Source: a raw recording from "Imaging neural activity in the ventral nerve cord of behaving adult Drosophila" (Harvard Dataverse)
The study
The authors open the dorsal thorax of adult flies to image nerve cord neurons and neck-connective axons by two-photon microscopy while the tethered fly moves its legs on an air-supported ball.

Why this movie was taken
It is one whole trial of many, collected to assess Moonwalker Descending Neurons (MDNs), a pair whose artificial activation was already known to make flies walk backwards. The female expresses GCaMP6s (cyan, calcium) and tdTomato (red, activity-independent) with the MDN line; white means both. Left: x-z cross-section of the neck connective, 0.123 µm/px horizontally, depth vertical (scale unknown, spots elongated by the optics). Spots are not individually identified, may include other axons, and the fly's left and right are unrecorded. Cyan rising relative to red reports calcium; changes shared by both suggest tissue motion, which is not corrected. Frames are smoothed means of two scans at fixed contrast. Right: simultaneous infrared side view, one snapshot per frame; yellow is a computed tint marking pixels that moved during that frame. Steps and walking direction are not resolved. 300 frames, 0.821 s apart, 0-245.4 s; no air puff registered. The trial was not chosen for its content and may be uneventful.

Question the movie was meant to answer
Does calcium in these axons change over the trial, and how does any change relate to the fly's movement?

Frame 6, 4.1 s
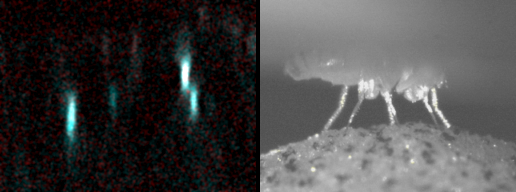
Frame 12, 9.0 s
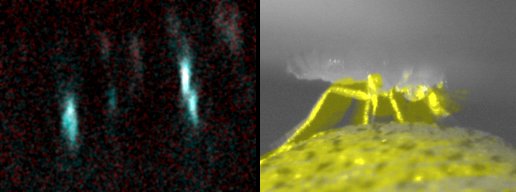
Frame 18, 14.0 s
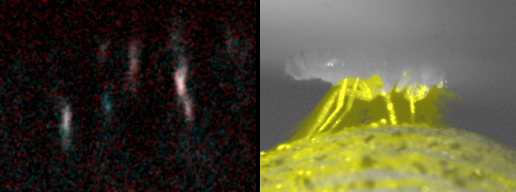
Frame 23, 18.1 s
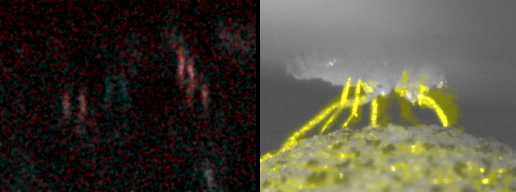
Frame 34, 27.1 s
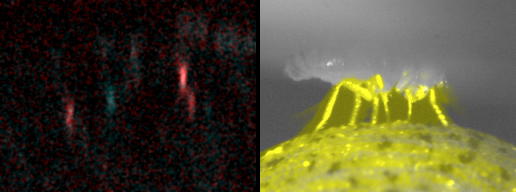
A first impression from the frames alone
Only some halts drive these axons, and the two strongest responses share a gathered-in hind-leg stance. Seen in frames: GCaMP6s dominates in the halts at 4.1-6.6 and 176.5-188.8 s, when the hind legs stand steeply and close under the body. At 141.2-146.9 s both hind legs trail far back after a lifted sweep, and calcium falls to its low state. At 34.5 s a hind leg is also stretched back and calcium stays low. At 125.6 s the stance and the response are both intermediate. Legs are also drawn in at 131.3 and 245.4 s, when the upper stacked axon is high. Established from other work: MDN output acts strongly on hind-leg circuits. Inference: hind-leg configuration, or the motor plan that sets it, may gate the response, either by descending command or ascending proprioception. Posture cannot be the whole rule, because calcium ebbs from 187 s without a step.

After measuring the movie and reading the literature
Hind-leg stance does not set stopping-related calcium
In one fly, axons labelled by a backward-walking nerve-cell line brightened clearly at 8 of 12 stops, and did so equally often (4 of 6 each) whether or not the hind legs trailed, so the proposed leg-posture rule does not hold.

What could not be tested comes first. The cause of the calcium rises is open, because ball direction could be matched in only 89 of 689 moving frames, full joint angles were not tracked, and nothing was manipulated. All positive evidence comes from three trials of one fly.

The first reader noticed that these neck axons light up at some stops and not others, and proposed that the two strongest responses share hind legs gathered under the body. The first half holds; the second fails.

In the main movie the GCaMP6s/tdTomato ratio is 0.34 in walking, 2.39 and 2.32 in the stops from 2.5 and 174.9 s, 0.89 at 121-128 s and 0.49 and falling at 141-147 s. All three profiles move together. Averaging two scans, smoothing and fixed contrast clip the peaks and blur onsets, but cannot create a six-fold ratio change with little red change; an unmasked window gives the same result. Red and green do co-vary (r 0.70), so a minor share is motion or focus. The side view shows one projection, so a posture difference across the body could be missed.

The outermost hind leg stands at the same place in the 4-6 s and 121-128 s stops despite a 2.7-fold calcium difference, and is much further in only at 175-205 s. The other hind leg is further in at 4-6 s, which favours the reader, as does the rank order of the main movie's four stops.

Two more trials of the same fly decide against the rule. Of 12 stops with a filmed onset, 8 give a strong rise: 4 of 6 with trailing legs and 4 of 6 without. Position and rise are unrelated by four measures (rho -0.04 to 0.08). The still-frame correlation reverses between trials. The reader's own refutation condition, that trailing stances evoke the response equally often, is met.

What remains is a tendency for calcium to rise when walking ends, significant in each of the three trials but not specific: 5 of 15 rises happen during movement, and a second fly's brief pauses show none. Preceding grooming is a weak, non-significant candidate.

The nearest known paper is the source itself, which ties MDN events to brief backward walking; that account is not excluded here. A study of ascending neurons found rest encoding but no evidence of joint-angle encoding. The posture claim is scored as not real; the rise at stops deserves a test with ball velocity in all trials and flies.

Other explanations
1. Brief backward steps or backward drive at the stop and during movement (source paper's account), about 45%. For: the paper reports MDN events before anterior ball rotations, and 5 of 15 rises happen while moving. Not testable here: texture matching succeeded in 89 of 689 moving frames and showed no relation to calcium (rho 0.00).
2. Preceding behaviour (grooming or fidgeting gives a weak response), about 25% as a partial cause. For: main f173 and 1315 f201 follow mixed movement (index 0.35, 0.28). Against: 1300 f264 rises 1.71 after 0.345; main f148 rises 0.50 after vigorous walking at 0.435; rho 0.47, p 0.14, n = 11.
3. Hind-leg posture or proprioception as gate, about 7%. For: order within the main movie (n = 4) and the second hind leg at f6. Against: 4 of 6 trailing stops strong.
4. Tissue motion or focus as the main cause, under 5%. For: red-green correlation 0.70, 0.58 and 0.31 in the three trials. Against: 6-fold ratio change with little red change, and equally still stops differ.
5. Carry-over from an earlier rise: explains the high level just before f173 (0.61), not the absence of a new rise.

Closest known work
Nearest: PMC6197219 (opened, passages): same data and cells, activity tied to backward walking; stops and stance not treated. PMC7710706 (opened, passages): MDN activation acts most strongly on hind legs (LBL40, LUL130); stimulation, not natural activity versus stance. PMC10076225 (opened, passages): ascending neurons encode states including rest, with no evidence for joint-angle encoding; other cells. PMC9605690 (opened, passages): a very small fraction of descending neurons encode rest; MDNs not singled out there. PMC11446846 (opened, passages): halting neurons and MDN co-activation; no MDN recordings at spontaneous stops in the passages read. PMC13001486 (opened, passages): synchronous MDN firing starts backward walking. Left as new: nothing for the posture rule; only an undescribed, unexplained rise at many stops of one fly.

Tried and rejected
Hind position as predictor: 12 stops, four measures of response, rho -0.04 to 0.08; 203 still frames, sign inconsistent. An earlier split gave rho -0.62 (p 0.056) for peak and -0.72 (p 0.02) for rise outside the main movie (n = 10), the reverse of the reader's rule, but it included two trial-start halts with no filmed onset (first side-view frame black) and vanished without them (rho -0.01); I do not claim a reversed rule. Vigour of preceding movement: not significant. Ball direction: not measurable. Second fly: 7 brief pauses, mean change -0.16, p 0.885; weak negative, not comparable full stops. Movement versus ratio over whole trials: rho -0.58, -0.48, -0.22, so the rest association is weakest in 1300. Correction to my first report: I had called six strong stops 'trailing'; two of them (1315 f140, f242; hind x 67-69) are no more trailing than main f4-9, so the count is 4. In a check one printed range was frames 118-136, not seconds; the right frames are in a check.

